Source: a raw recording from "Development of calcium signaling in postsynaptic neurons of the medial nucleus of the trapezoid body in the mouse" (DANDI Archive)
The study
The MNTB is an auditory brainstem relay of glycinergic neurons, each driven by a giant glutamatergic synapse, the calyx of Held. The authors image calcium in slices from mice aged one day to three weeks, spanning hearing onset (about day 12), while giving receptor agonists or trains of electrical stimuli.

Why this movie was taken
It is one of many recordings made to compare ages and transmitters. Here GABA and glycine were applied to a slice from a male mouse, postnatal day 21 by its metadata (an analysis file says 3). Widefield GCaMP fluorescence brightens as calcium rises. Left: fluorescence at fixed contrast, not bleach-corrected. Right: smoothed dF/F against the first 40 s, roughly bleach-corrected (black -4.5%, dark grey no change, white +13.5%). Motion is not corrected: paired light and dark edges suggest tissue movement, slow darkening of cells may be bleaching, and bands or uniform shifts may be optical. The clip covers 0 to 594.7 s in 100 frames, about 6 s apart (every second raw frame, pixels binned 4x4). Application times, doses and scale are not recorded; orientation is uncertain.

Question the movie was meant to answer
Does calcium in the cells of this slice change during the recording with GABA and glycine, and if so when, where and in which direction?

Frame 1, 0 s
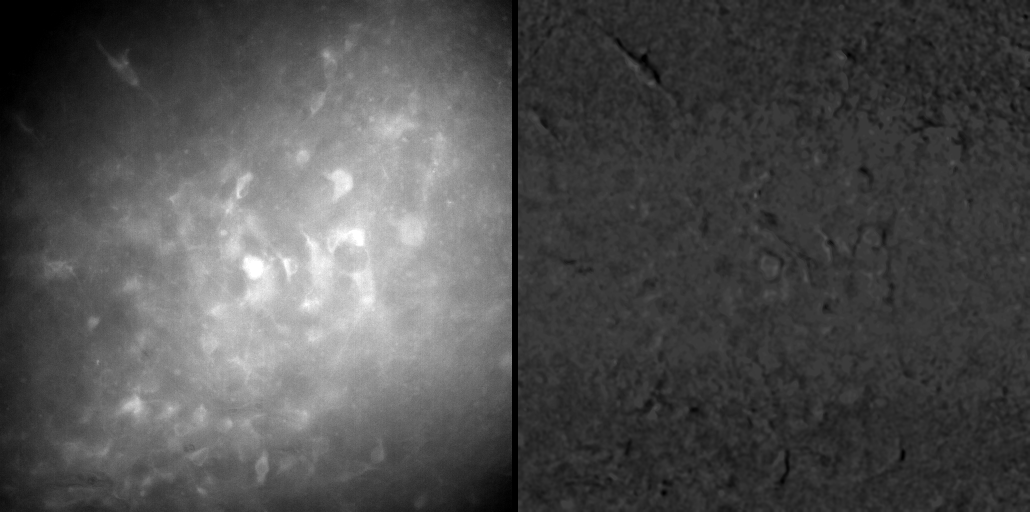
The neurons of this MNTB slice are at rest, waiting to be tested with two inhibitory transmitters. In life each glycinergic principal neuron is fired by one glutamatergic calyx of Held, and its spikes open voltage-gated calcium channels. GABA and glycine open chloride channels instead, so their effect on calcium depends on internal chloride. In other immature neurons, NKCC1 keeps chloride high and these transmitters can depolarise the cell enough to admit calcium; later KCC2 lowers chloride, and they hyperpolarise or shunt it. A P21 slice would therefore be expected to show little rise or a small fall, a P3 slice possibly a clear rise, and the records disagree on age.

GCaMP marks scattered somata, some rounded and others tapering into processes, over a haze from out-of-focus cells and neuropil. A few central somata are much brighter, which could mean more indicator, a shallower position or raised resting calcium, as in damaged cells; raw brightness cannot separate these. dF/F lies near zero almost everywhere, partly because this frame belongs to its own baseline. The thin dark and light rims along cell edges probably reflect slight tissue displacement, so no soma shows a convincing calcium transient yet.

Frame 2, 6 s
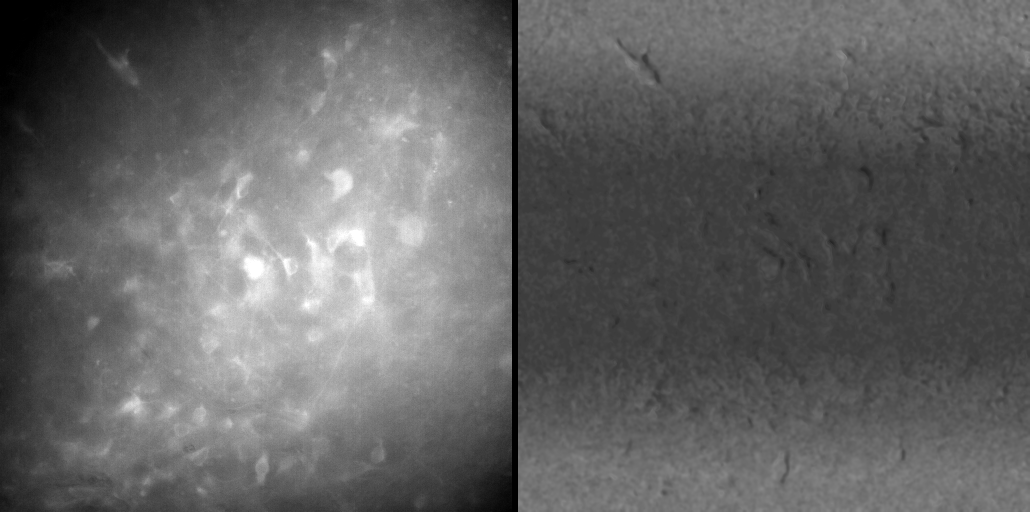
The neurons appear to have stayed at rest, with no soma showing a calcium change of its own over these 6 s. dF/F did rise near two opposite edges of the field while the middle stayed near zero, but somata, neuropil and cell-poor tissue brightened together there, in straight bands that ignore every cell outline. Calcium entering through voltage-gated channels should instead pick out individual somata and processes, and even a wave spreading through neuropil or glia would be unlikely to form two mirror-image bands. A lamp fluctuation caught by the camera's row-by-row readout is the likelier cause.

The bright central somata hold their intensity and shape, and their thin rims persist much as before, which fits a small tissue offset from the baseline average rather than activity. This interval therefore says nothing yet about GABA or glycine; a real response will have to stand out from the tissue immediately around each cell.

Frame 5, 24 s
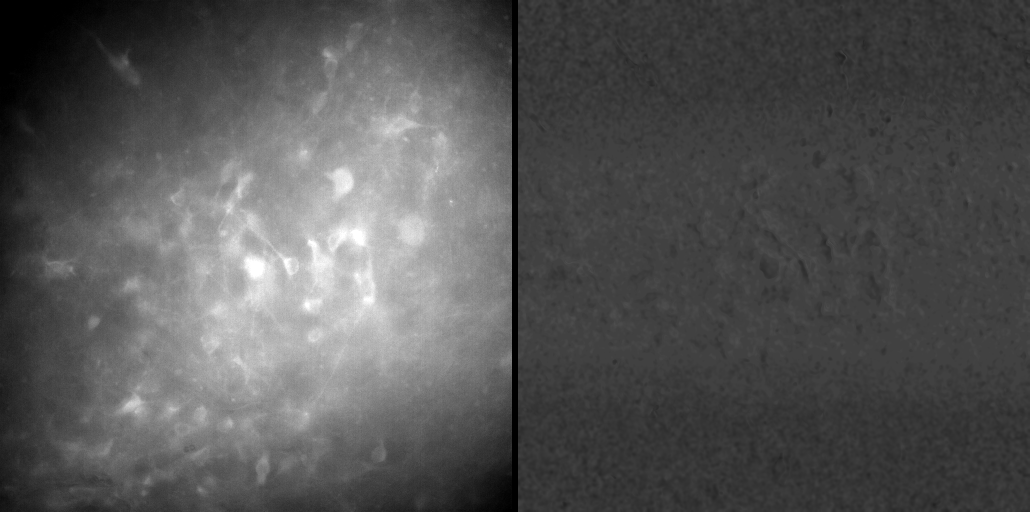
The neurons still appear to be at rest: no soma or process brightens on its own in these 18 s, which lie within the baseline window. The edge bands persist at 12 s, are largely gone by 18 s, and by 24 s leave both edges slightly below baseline. Somata and neuropil change together throughout, which strengthens the optical reading over calcium rising and then being cleared.

The one cell-shaped change is in the very bright, rounded central soma, which is slightly brighter than its surroundings at 6 s and slightly darker across its whole body by 24 s. A small fall in resting calcium could do this, but faster bleaching of a strongly fluorescent cell or a focus change is at least as likely. The nearby long process and its soma look crisper now, and light-dark edges flank the process, so the tissue has probably shifted a little. This dip is too small to call inhibition by GABA or glycine.

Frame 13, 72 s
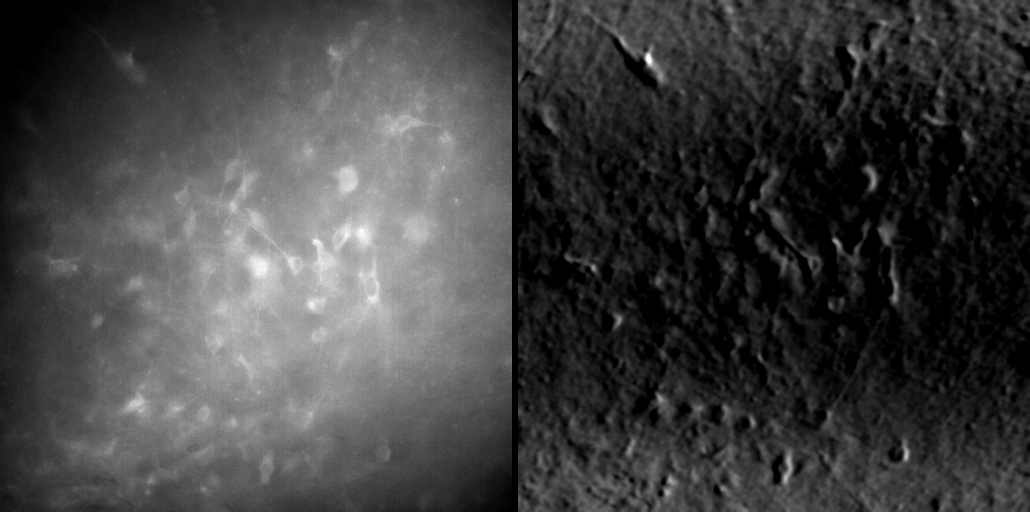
Two cells near one margin probably have brief calcium rises, while most neurons show no separable response. A dim, tapered cell with a short process, already faintly visible at 36 s, brightens about 4% against its surroundings along its whole body at 42 s, keeps roughly half of that at 48 s and is back to its earlier level by 54 s. A second dim soma, still closer to the margin, brightens by a similar amount at 48 and 54 s and fades by 60 s. Both cells are there before and after and neither gains a dark partner, so passing debris or displacement fits poorly. A rise and decay over 6-12 s suits GCaMP after a burst of spikes; whether it was spontaneous or driven by early transmitter cannot be told.

The slice also slides, fastest around 54 s, giving somata and processes matched light and dark flanks, including a crescent on a large rounded soma. Bath flow or mechanical drift could do this, and swelling is a guess. From 36 to 66 s fluorescence falls about 3% in somata, neuropil and cell-poor tissue, as much at the margins as in the centre; the margins look spared only because an edge brightening had raised them first. Focus or illumination change is likelier than GABA- or glycine-driven inhibition, though a modest calcium fall could be hidden beneath it.

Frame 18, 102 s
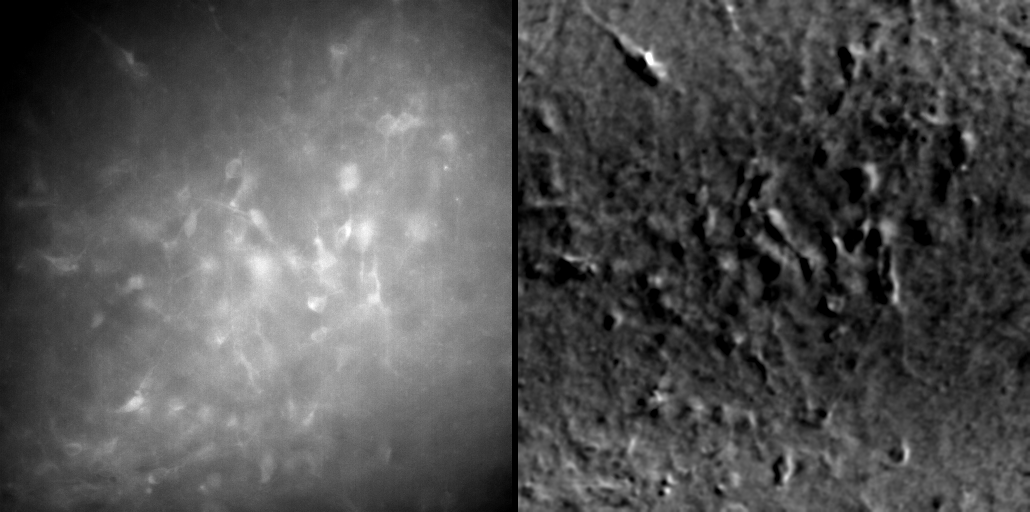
The neurons show no convincing calcium rise in these 30 s, and the broad darkening partly reverses. From 78 to 102 s fluorescence climbs about 1.5-2% in centre and margins alike, roughly half of what it had lost since 36 s. Somata, neuropil and cell-poor tissue share the climb, which favours focus or illumination over release from GABA or glycine, although its slow pace alone would allow transmitter leaving the bath. A separate event at 84 s dims only the two opposite edges, by about 3%, and is gone by 90 s while the centre is already brightening. That one-frame dip along straight edges looks like illumination, not a spread of the central darkening.

As the background recovers, several central somata stay darker than the tissue around them, including the very bright rounded one. A lower resting calcium under hyperpolarising or shunting transmitter could leave such cell-sized deficits, but the slice also changes depth: the soma ending the long process loses its outline, a ring-like neighbour blurs, and two somata nearby and a fine process sharpen. Defocus, displacement and bleaching therefore probably explain most of the deficits. Only a deficit that reverses while focus holds would point to inhibition.

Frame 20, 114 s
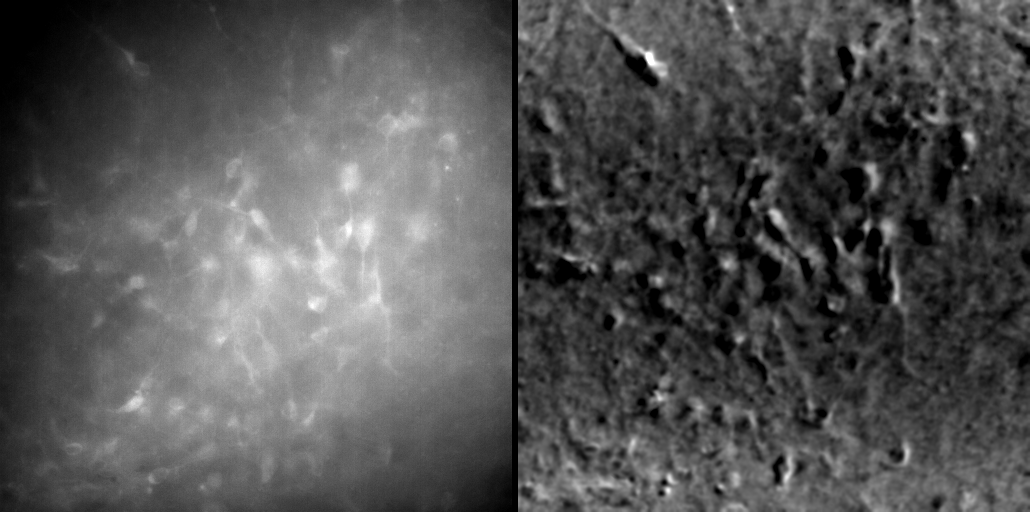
The neurons show no new calcium rise in these 12 s, and the dark soma-sized deficits left after the broad dimming neither recover nor clearly spread. Transmitter-held hyperpolarisation could keep calcium low this steadily, but a lasting change in tissue position or bleaching would do the same, so the test of reversal at stable focus is still unmet.

Focus is in fact still shifting. By 114 s the large, bright blocky soma shows a thin process reaching toward the small bright cell below it, and a neighbouring soma's descending process sharpens. Meanwhile the paired ring-like somata farther out lose their outlines; such rings are probably cytoplasmic GCaMP around a nucleus that excludes it. Some structures sharpen as others blur, which points to a slightly different depth coming into view rather than calcium filling the processes. The surrounding neuropil stays slightly below baseline, with no cell-specific response to GABA or glycine resolved.

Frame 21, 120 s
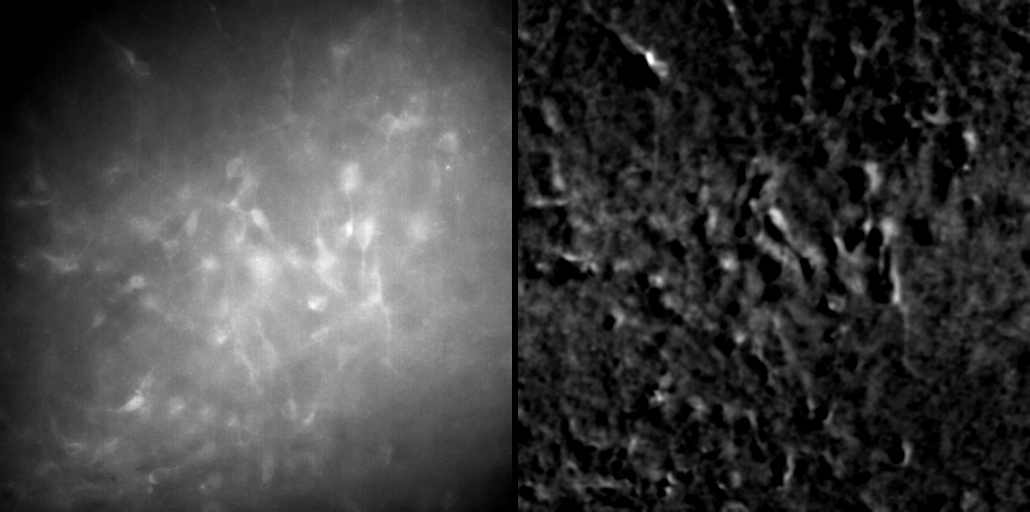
The neurons show no calcium change of their own in these 6 s, although much of the slice dims again. The loss is about 5% near the two opposite edges that brightened at 6 s and only about 0.3% through the central band, and somata, neuropil and cell-poor tissue near the edges drop together. Chloride entry through GABA-A or glycine receptors could lower calcium across many neurons by closing voltage-gated channels, but it should do so cell by cell and should not spare the crowded central group along a straight border. Quiet neurons, with little resting calcium entry, would also have little signal to lose. An illumination change is again likelier.

The cells keep their detail: the long descending process, the bright-flanked central somata and the crescent on the rounded outlying soma hold their shape and stand out from their surroundings much as before. Tissue position and focus therefore seem steady over this step. Near the edges the dark soma-sized deficits appear larger mainly because nearby tissue has also reached the display floor, so a small added calcium fall there cannot be excluded.

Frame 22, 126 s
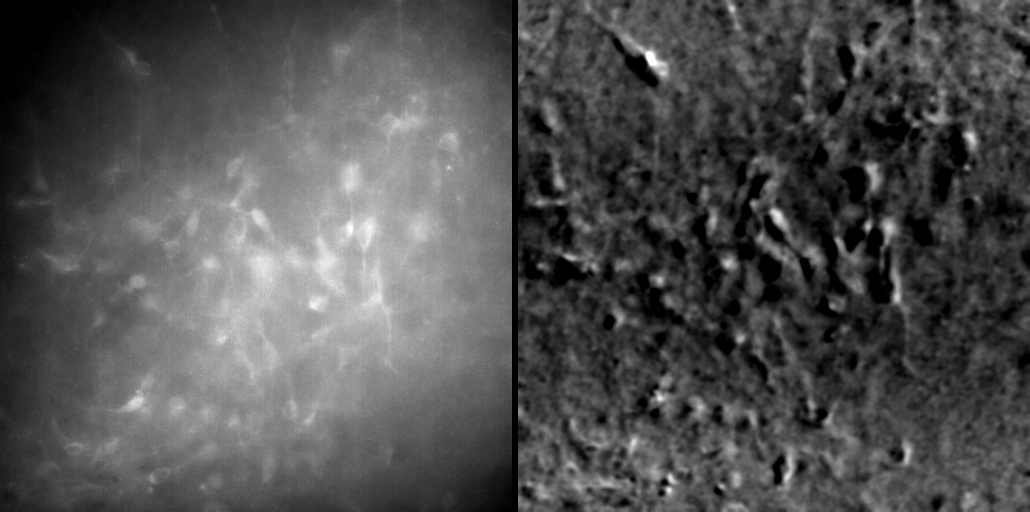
The neurons again show no calcium change of their own, and the dimming seen at 120 s reverses within this single 6 s step. Somata, neuropil and cell-poor tissue brighten together, most strongly near the same two opposite edges and least through the centre, which ends still slightly below baseline. GCaMP itself could follow a change this fast, but washing GABA or glycine out of a slice usually takes longer, and relief from inhibition should show in individual somata. The rapid return therefore strengthens the illumination reading.

With the background restored, the dark deficits shrink back to discrete soma-sized patches, supporting the view that their apparent growth was shared dimming. The outlying tapered neuron regains a dark flank beside its bright edge, the signature of displacement. Central cells keep their outlines, so focus seems steady, yet their deficits do not lift. Lasting displacement or bleaching explains that most simply; sustained inhibition remains possible but unsupported.

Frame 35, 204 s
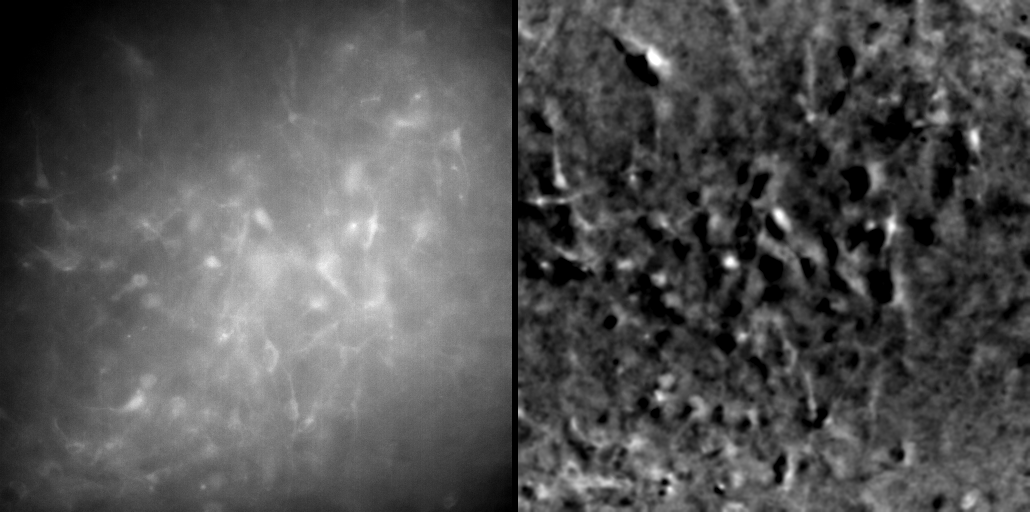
The neurons show no convincing transmitter response over these 78 s: no soma flashes and fades, and the soma-sized deficits neither lift nor spread as a group. The one brief local rise is in a small round spot, much smaller than a soma, just beside a ring-like marginal cell. It stands about 6% brighter at 162 s alone, in the same place before and after, while the cell beside it barely changes. Calcium entering a process or terminal for a few seconds is possible, but one spot in one frame does not point to GABA or glycine. Shorter events falling between frames could be missed.

The gradual changes follow a slow drift in depth. The outlying tapered neuron and the central descending process blur, while a marginal soma with its upright process, several branched cells and a ring-like soma with a process come into view. The tapered neuron's deficit broadens as its soma defocuses, direct support for deficits marking where somata lay in focus during baseline, rather than neurons held inhibited.

One small round soma beside the crowded central group brightens gradually and stays bright by 204 s. Slow calcium loading is possible, but sharpening focus is at least as likely. A mild dimming at 138 s largely recovers and is shared by cells and neuropil, so it too looks optical.

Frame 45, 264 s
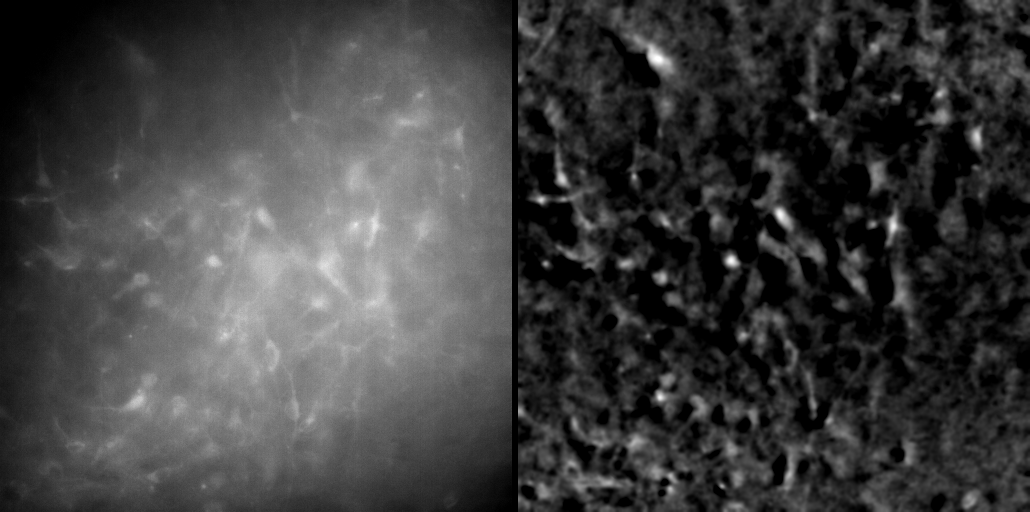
The neurons show no calcium rise of their own over this minute, but the slice slowly dims. Unlike the earlier 6 s dips, dF/F sinks gradually from about 216 s and is lowest at 264 s, which is slow enough for a transmitter reaching the tissue through the bath. GABA or glycine could lower calcium by hyperpolarising or shunting neurons, and bicarbonate leaving through their channels could also dim GCaMP by acidifying cells. Yet neuropil and cell-poor tissue fall along with the somata, so residual bleaching or lamp drift is at least as likely. The dark deficits merge mainly because the tissue between them reaches the display floor.

The small round soma that brightened earlier keeps its shape and stands out steadily, with no decay like that of a transient, so a lasting focus change still fits best. Branched cells and ring-like somata mostly keep their outlines, so depth drift has slowed and cannot easily explain such a broad decline. Whether the dimming reverses will be informative.

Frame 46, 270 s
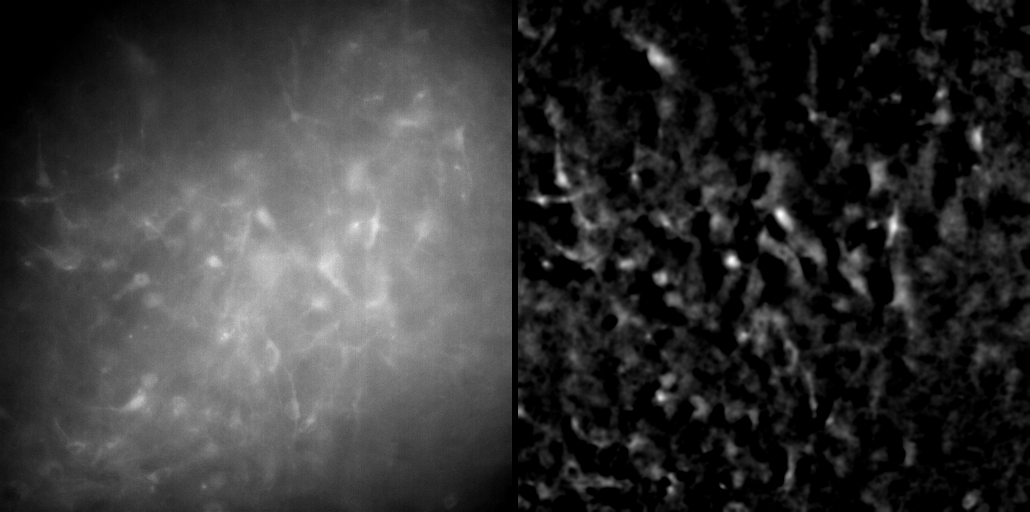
The neurons show no separable calcium change in these 6 s; the slice dims again, but in a different pattern from the slow decline before it. The new loss is concentrated toward the two opposite edges that flickered at 6 s and 120 s, where somata, processes and cell-poor tissue sink together, while the central cell group holds nearly steady. GABA or glycine spreading through the bath should not spare a straight central band, nor act equally on cells and the tissue between them, so this step again looks like illumination. It says little about the slower fall since 216 s, which could still be drift, bleaching or a modest transmitter effect.

The tapered soma, the bright central somata and the descending process keep their shapes and flanks, so focus appears stable. Near the edges, the dark deficits merge because the surrounding tissue reaches the display floor, not because more neurons have visibly lost calcium.

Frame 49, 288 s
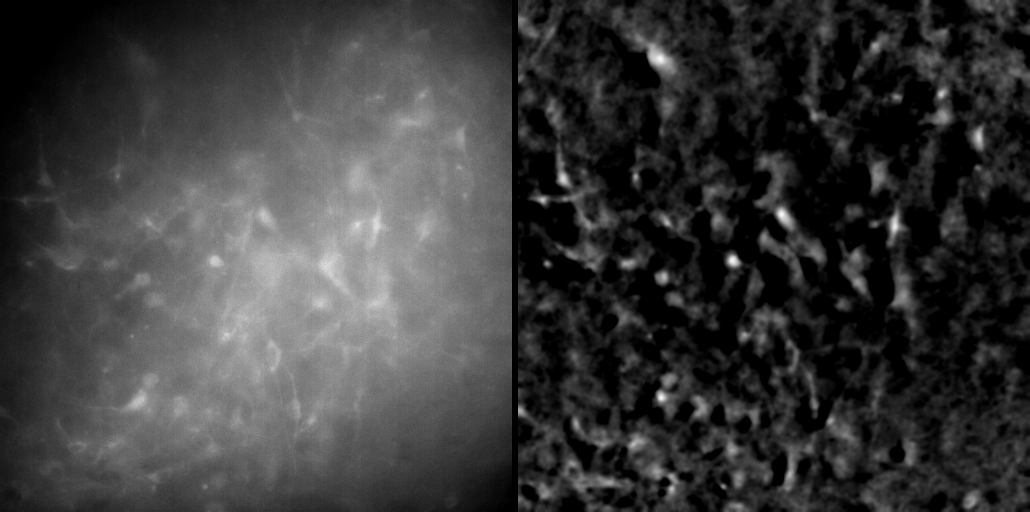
The neurons show no calcium rise or fall of their own in these 18 s, but the dimming separates into two parts. The loss near the two opposite edges reverses by 276 s, when somata, processes and cell-poor tissue there brighten together by about 3%; the slower decline then carries on to 288 s. Relief from GABA or glycine should not return cells and the tissue between them in one step along straight edges, so this again looks like illumination.

The crowded central group does not recover with the edges: it loses nearly 1% more by 276 s, and many of its somata and much of its neuropil stay at the display floor through 288 s. A lasting calcium fall in this cell-rich region under hyperpolarising or shunting transmitter is possible, but bleaching or residual drift explains it as well, since the margins sink too. The tapered somata, descending process and small round bright soma keep their shape and contrast while the tissue slides slightly sideways by 288 s, so focus seems steady and no neuron stands out as newly inhibited or excited.

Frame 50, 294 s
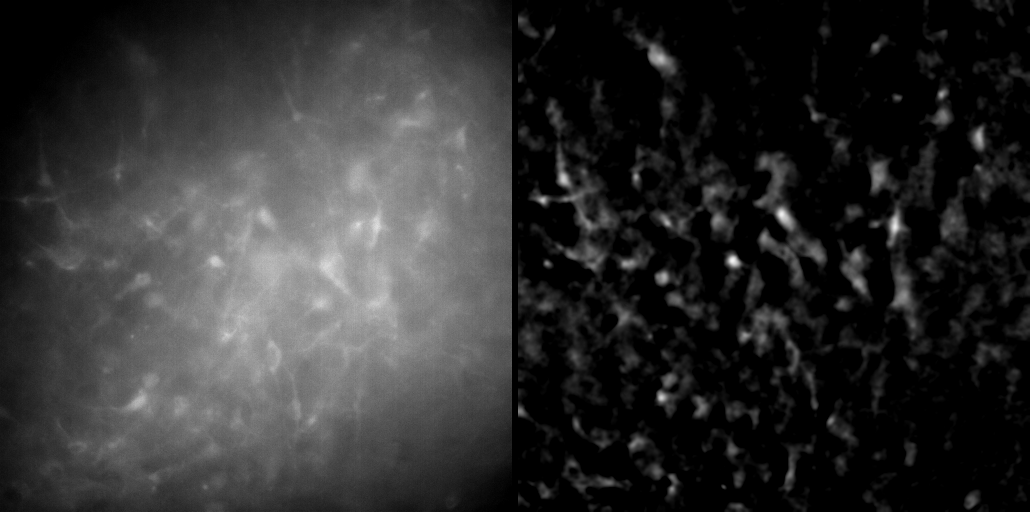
The neurons show no separable calcium change in these 6 s. The slice dims again toward the same two opposite edges as at 120 and 270 s, while the central band, including its bright somata and the small round soma, holds nearly level. The descending process crosses this gradient and is informative: its upper part changes little, but its far end dims together with the neuropil beside it. Hyperpolarisation or shunting by GABA or glycine could lower calcium in one neuron, but would be unlikely to grade the loss along a process in step with the cell-poor tissue around it. A change in illumination fits better.

Somata and processes keep their shapes and flanks, so focus seems steady. Near the edges, cells now stand out as isolated patches because the tissue between them has reached the display floor, not because they have become active. A small calcium fall could be hidden there, and the lasting central deficit remains unexplained.

